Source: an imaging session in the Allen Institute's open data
# One picture, changing cells: eye position and running in the upper layers of mouse visual cortex

A mouse with its head fixed watches the same photograph flash again and again. One might expect the same neurons to answer each time. In this mouse they did not. Its eye moved in a sawtooth, jumping a few degrees and sliding back, and as it did so some cortical cells faded and others took over. Nearly two thirds of picture responses depended on where the eye was pointing. Yet the mouse, which was rewarded for reporting changes of picture, did not mistake these handovers for changes.

Two other things reshaped the response to an unchanging picture. When the mouse stood still, the responding cells lost more than half their signal. And over the hour about half of the responses grew or faded, while their sum stayed level.

## The circuit and the experiment

Primary visual cortex is the main cortical entry point for signals from the eye. Its layer 2/3 excitatory neurons each view a small patch of the retinal image, respond to particular patterns within it, and pass the result to higher visual areas. Local inhibitory neurons keep most of them quiet most of the time.

This session followed 253 such cells, 175 micrometres deep, in a four-month-old female mouse. They carried GCaMP6f, a protein that brightens as firing lets calcium in, and were imaged 31 times a second. Responses are given as rises above resting brightness, with the glow of the surrounding axons and dendrites, the neuropil, subtracted.

For an hour, a photograph appeared for a quarter of a second every three quarters of a second. After a series of repeats it changed to another, and a prompt lick earned water. A few flashes (171) were omitted. Five minutes of grey screen came before and after, and a short film came last. The mouse had learned the task with other photographs and was seeing these eight for the first time.

It caught 133 of 204 changes, typically licking after 0.35 seconds, and licked on 6 of 28 sham changes. It ran on its disc for 81% of the task. Everything below comes from this one session unless credited to other work.

## A quiet sheet in which each picture wakes a few cells

Before the task the mouse ran at 44 cm/s in front of the grey screen, and the cells were nearly silent. They averaged 0.08 large calcium transients per minute, and only 31 produced any. In the first five minutes of pictures the rate rose almost thirtyfold, to 2.3, although the mouse ran at half the speed. But on the closing grey screen half the cells were active and the rate was 0.7, a third of that during the last pictures.

In all, 112 cells responded to the appearance of a picture, 85 of them to only one of the eight. That makes 149 pairings of a cell with a picture, which I call responses below. Some weak ones are uncertain: the strictest neuropil subtraction leaves 84 cells. Their drive typically peaked about 110 milliseconds after onset. Twenty-six cells fired when a picture vanished, and 19 of those did not respond to its arrival. The film reliably drove 48 cells that no photograph had, so some of the silence reflects narrow tuning.

Each picture recruited 10 to 31 cells at onset, and the population identified the picture on 92% of held-out flashes. The picture that recruited the fewest cells was also the one the mouse caught least often: 6 of 25 times, against 71% for the rest. That picture may have been a weak stimulus throughout the cortex. But the neuropil responded to it normally, and among the other seven there was no clear link between response size and detection.

Sparse, picture-specific responses are standard for this cell type and task (Garrett and colleagues, eLife, 2020). They probably arise because only a well-matched pattern lifts a cell over the threshold set by inhibition.

## A few degrees of eye movement change which cells answer

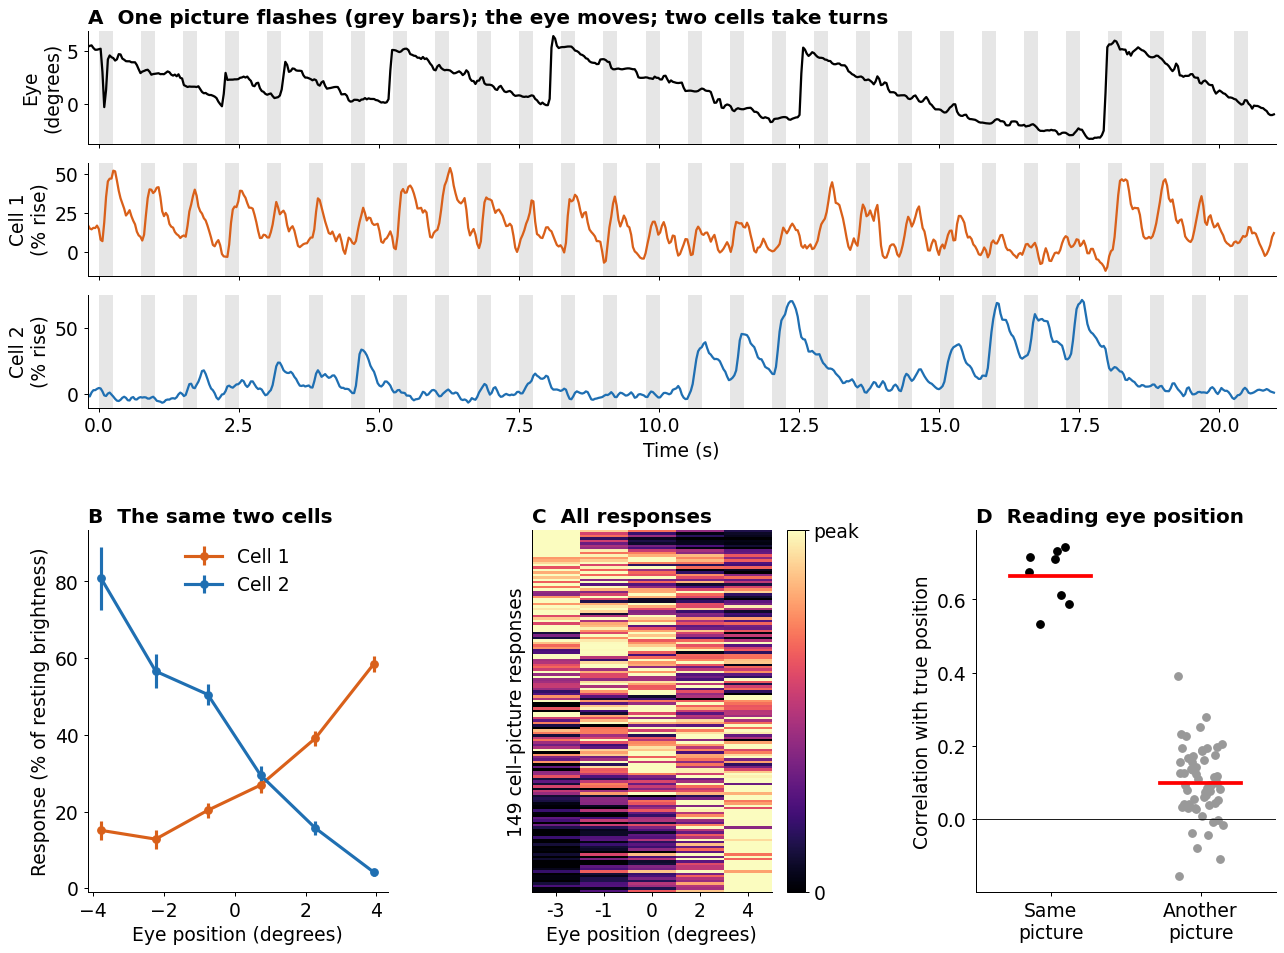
The eye made a horizontal jump, or saccade, about every two seconds. Four in five went the same way, typically by about 4 degrees, and the eye then slid back over the following seconds. Saccades in that direction were more than three times as frequent during running as in sustained rest, and one accompanied nearly nine in ten starts of running. The eye's usual range was about 8 degrees. These angles are approximate, resting on an assumed eye size.

Panel A shows an especially clear stretch. Two cells respond to the same picture. The first answers just after each saccade and fades as the eye slides back. The second answers at the far end of the slide and falls silent at the next jump. Watched without an eye camera, the first would seem to adapt and the second to sensitise.

Such dependence was the rule. Of the 149 responses, 96 depended on horizontal eye position after allowing for running, pupil size, licking, brain movement and elapsed time. Fifty-three favoured one side and 43 the other, so the effects largely cancel in a population average (panel C). Between eye positions about 6 degrees apart, responses differed 2.6-fold, with each cell's favoured side judged on separate trials. The dependence was just as strong on flashes with no recent saccade.

Among the 51 stronger responses, eye position alone accounted for 8% of flash-to-flash variance. Elapsed time accounted for 5%, running for 3%, and quick pupil fluctuations and brain movement for none. Most variance remained unexplained. Even so, one flash's worth of population activity located the eye to within about 1.1 degrees, against 1.9 for a blind guess.

There are two candidate mechanisms. The cells might receive a signal about the eye's position in its socket. Or the picture might simply slide across their receptive fields, bringing an edge into one and out of another. A position signal should push a cell the same way whatever is on the screen. Yet of 12 cells sensitive to eye position for more than one picture, four favoured opposite sides for different pictures. A readout of eye position learned on one picture worked on new flashes of that picture, with a correlation of 0.66, but barely on other pictures, at 0.10 (panel D), though those also drive mostly different cells.

Sliding of the retinal image is therefore the likely cause. A readout also failed on the nearly silent opening grey screen (0.08). However, during omitted flashes and on the closing grey screen the cells carried some information about eye position (about 0.15 to 0.35, depending on the measure). This could come from the screen's edges, or from a small non-visual signal.

The moving eye also made cells look coupled. Pairs favouring the same side fluctuated together, with a correlation of 0.11, and pairs favouring opposite sides fluctuated in opposition, at −0.06. Allowing for eye position reduced these to 0.05 and zero. And it carried a cost. A picture readout learned at one end of the eye's range was 90% correct there and 66% correct at the other end, where guessing would give one in eight.

## The steep dip after a change is mostly the mouse stopping

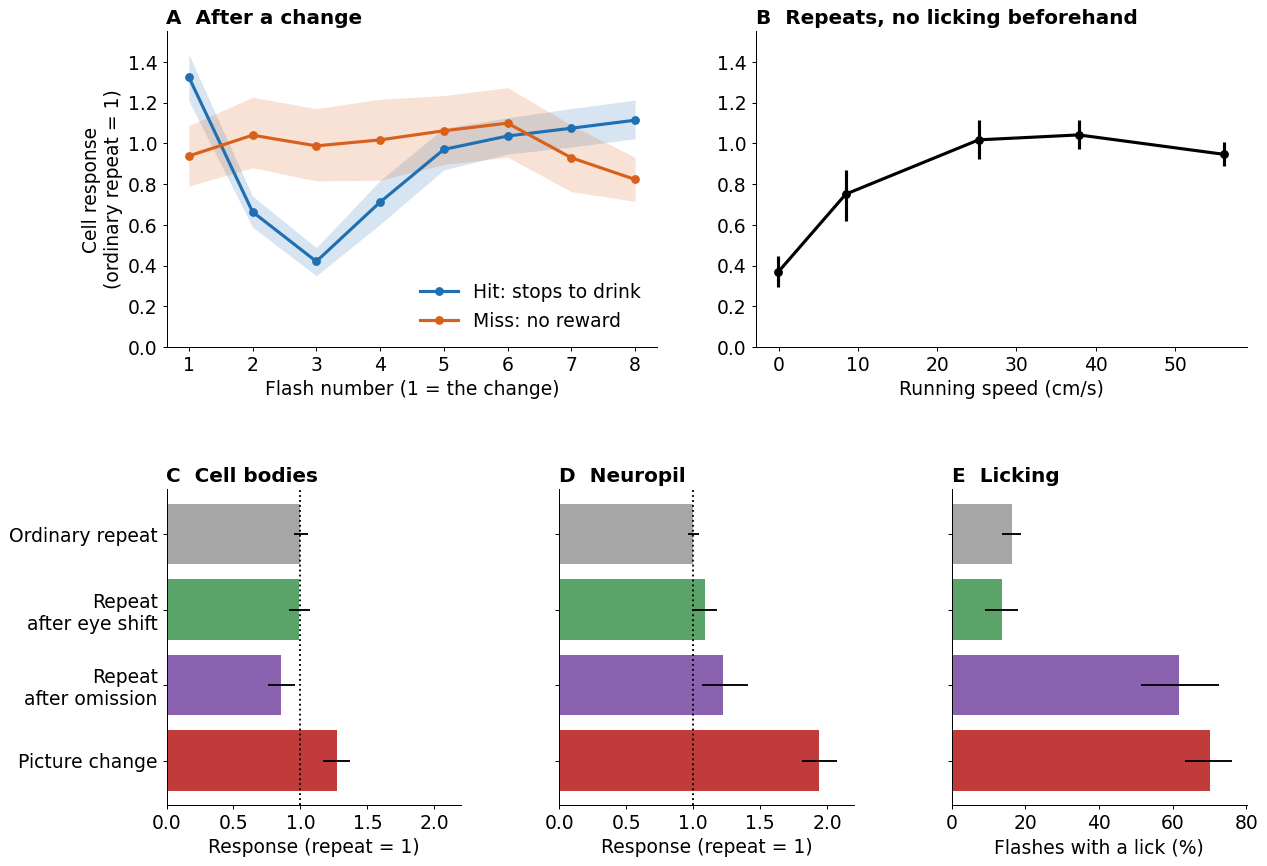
After a detected change, the cells tuned to the new picture seemed to adapt steeply (panel A). Taking an ordinary repeat during running as 1, they gave 1.33 to the first flash, 0.66 to the second and 0.42 to the third. But by the fifth flash they were back at 0.97, though the picture was still the same. After missed changes there was no dip.

The dip followed the animal's behaviour. On a hit the mouse braked from about 40 cm/s to a standstill within half a second, drank, and set off again two to three seconds later. Its pupil narrowed by 7% during the pause. Reward was not needed for the effect: when the mouse stood still without having licked, responses were 0.37 of their running size (panel B). They recovered with speed and levelled off by about 25 cm/s. Matching session time or eye position did not remove the difference. It was milder in the neuropil (0.68) and in the average of all cells (0.62), so the cells that stood out in this mostly running mouse were especially dependent on running.

Running thus multiplied visual drive while adding almost no activity on either grey screen. This agrees with earlier work in which running raised pyramidal responses during visual stimulation but did little in darkness (Pakan and colleagues, eLife, 2016). The probable mechanism is a state signal that brings cells closer to threshold or changes the inhibition they receive.

Adaptation proper was present too, both fast and slow. After missed changes, with the mouse still running, the neuropil's response fell from 1.8 on the first flash to 1.4 on the second. Sharp, large calcium events in the picture's cells nearly halved, although their overall response fell little. And in 41 long series of one picture, counting only flashes during running, responses fell by 21% between flashes 6–12 and flashes 23–32, a span of about 14 seconds. Speed, pupil and eye position did not explain this decline. Synaptic depression or a build-up of inhibition could produce both forms.

## The size of the local response is not enough to explain the lick

A simple theory of this task is that repetition weakens synapses, a changed picture arrives through fresh ones, and the mouse licks when the response is large. A model built on this idea also reproduces the tendency of mice to lick at the flash after an omission, when synapses have had longer to recover (Hu and colleagues, PLoS Computational Biology, 2021).

Panels C to E compare four kinds of flash, all during running and with no recent licking. Changes fitted the theory. They raised the response of the picture's own cells 1.27-fold and that of the neuropil 1.9-fold. The mouse licked at 70% of them, against 16% of ordinary repeats. The size of this boost depends on the measure: counting only sharp events, which may include some neuropil signal, makes it nearly threefold.

Omissions fitted less well. No cell responded reliably to the gap, and the mouse seldom licked during it. But when the same picture returned, it licked on 62% of 86 occasions, almost as often and as quickly as for a real change. The picture's cells showed little or no rebound, giving 0.86 of their usual response, or 1.3 in sharp events. The neuropil rose only 1.2-fold, less than for changes the mouse missed.

Eye movements gave the opposite case. On 244 repeats the eye had moved more than 2.5 degrees since the previous flash, enough to shift the balance among active cells. The mouse licked on 14% of these, no more than usual. The picture's own cells gave their normal total (0.99), although a noisier average over all cells rose 1.26-fold.

Hits did bring larger responses than misses, 1.33 against 0.94. However, misses clustered late in the session, at lower running speeds and on one picture. With state, time and picture allowed for, the gap shrank to 0.16, with a standard error of 0.11. Other links to the choice survived these allowances. Sharp events gave about a third more signal on hits, and the neuropil responded about 15% more to repeats that drew a mistaken lick, perhaps partly in preparation for the movement.

Local activity was therefore related to licking, but its size cannot explain the licks after omissions. My guess is that the comparison is made downstream, by cells that pool over larger regions of the image. Such cells would tolerate a small shift, and their own synapses could recover during an omission.

## Over the hour, cells trade places while the total holds

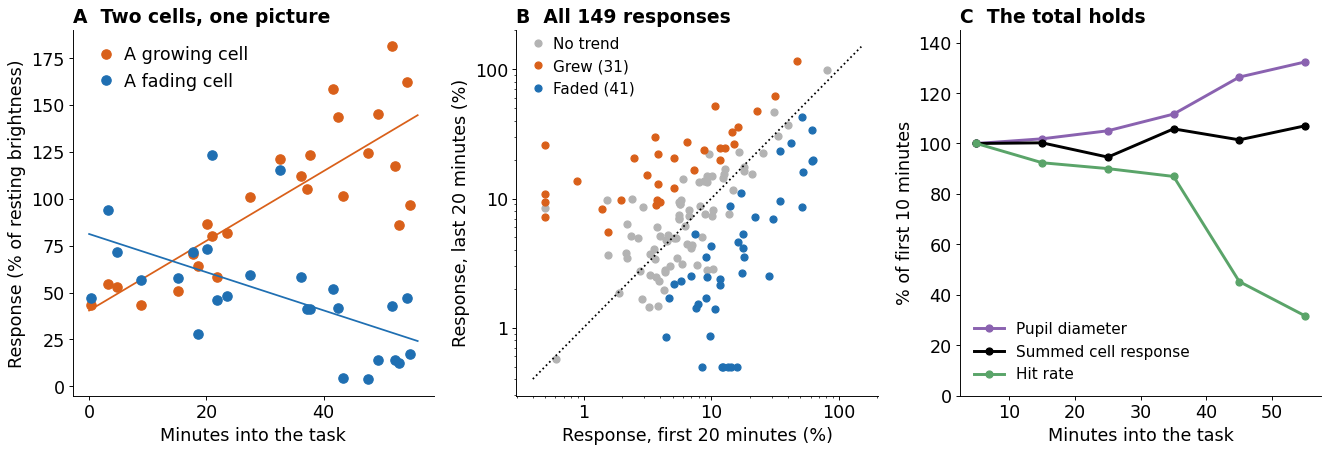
Since the pictures were new, one might expect responses to shrink as they became familiar. The neuropil's response to changes did fall, by about a quarter from the first twenty minutes to the last. But the summed response of the picture-driven cells to repeats, allowing for behaviour, held level between those periods (a ratio of 1.01). This was a balance across pictures: one picture's total halved, while another's rose by about three quarters.

Beneath that steady total, 72 of the 149 responses had a reliable trend; shuffling the order of the series left none. Thirty-one grew and 41 faded, and 61 of these changed at least twofold. The pattern of activity evoked by a picture correlated at 0.72 between encounters less than five minutes apart, but at 0.44 between encounters more than 45 minutes apart. Enough survived for recognition. A readout learned in the first twenty minutes was 78% correct in the last twenty, against 81% for one learned then.

The animal changed as well. Its hit rate fell from 95% in the first ten minutes to 30% in the last ten, mostly after the fortieth minute, while its pupil widened by 32%. It kept running for much of that time. This looks more like a sated or restless mouse than a drowsy one, and a wide pupil here did not signal attention to the task. The cortex went on identifying the picture on 87% of missed changes.

Responses to natural films are known to drift over weeks (Marks and Goard, Nature Communications, 2021), and it is tempting to see the start of such plasticity here. There are two plainer rivals. The tissue slid about 30 micrometres sideways under the microscope, so focus may have shifted too. Against that, response trends were unrelated to changes in the cells' resting brightness, and two responses of the same cell did not trend together (correlation 0.06). The eye also crept about 2 degrees vertically. Each cell's sensitivity to quick vertical movements partly predicted its trend (correlation about 0.3), even though vertical position was poorly measured. Given how much horizontal position mattered, a slowly changing retinal image remains a serious alternative to learning.

## Four unusual cells

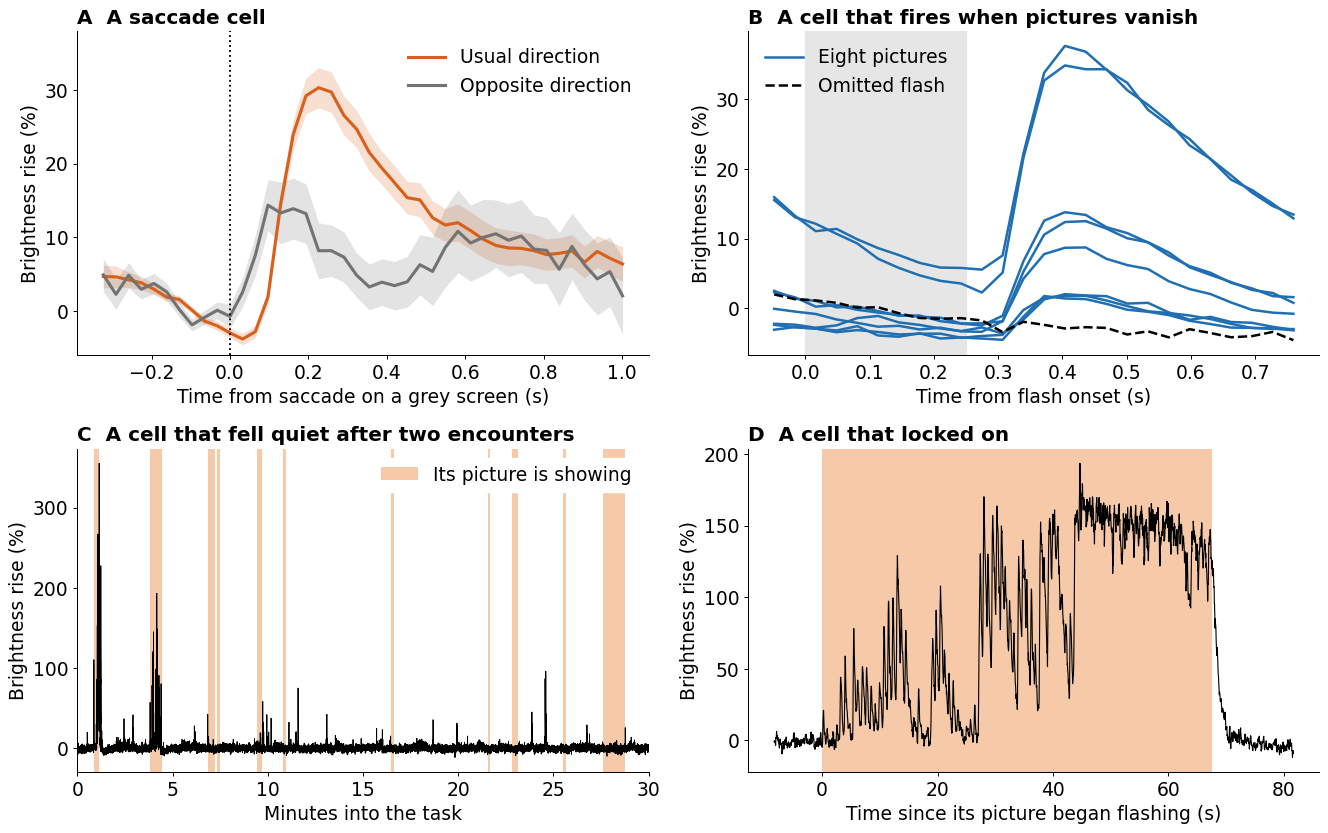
One cell reported saccades. On the grey screen, 88% of its large transients came within 0.6 seconds of a saccade in the usual direction, although such moments filled only 22% of the time. It began to brighten about a tenth of a second after the jump, responded more to larger jumps, and responded less to those in the opposite direction. Bursts of running without a saccade did not excite it. Only one other cell responded reliably to saccades on grey. Electrical recordings show that the pulvinar nucleus of the thalamus sends a direction-specific saccade signal to this area, and that many more neurons respond than were visible here (Miura and Scanziani, Nature, 2022). This cell may be a strong recipient, though its delay would also fit a visual response to the screen's edge.

A second cell fired at the disappearance of all eight pictures, by amounts that varied about tenfold, and at the appearance of almost none. It stayed quiet when a flash was omitted, so it followed the real stimulus and not the expected rhythm. It may rebound from inhibition, or be tuned to the local contrast reversal that occurs when a picture gives way to grey.

A third looked like a novelty detector. During the first two series of one picture its brightness rose by 51% and 22% on average, against about 1% at most in the remaining 23. It still fired at other moments, so it had not been lost from view. But its early responses depended on eye position, and came while the eye sat at a vertical extreme that it seldom revisited. The pattern it preferred may simply have slid off its receptive field.

The fourth locked on. About 44 seconds into a long series of its preferred picture, its separate responses fused into a plateau 150% above rest. The plateau lasted 24 seconds, bridging the grey gaps, and collapsed when the picture changed and the mouse stopped to drink. No other cell stayed strongly lit for more than about 8 seconds, and the surrounding neuropil showed no such plateau. It happened once, and the cell responded normally afterwards. Sustained firing that saturated the indicator is one guess; a self-sustaining calcium current is another.

## What this patch of cortex passes on

In this mouse, layer 2/3 carried a sparse and accurate report of the current picture. The picture chose a small pool of cells, eye position shifted the balance among them, and running set how strongly they answered. Most responses were not corrected for the eye's own movements, though the population kept much of the picture's identity across them. The size of the report did not dictate the animal's choice.

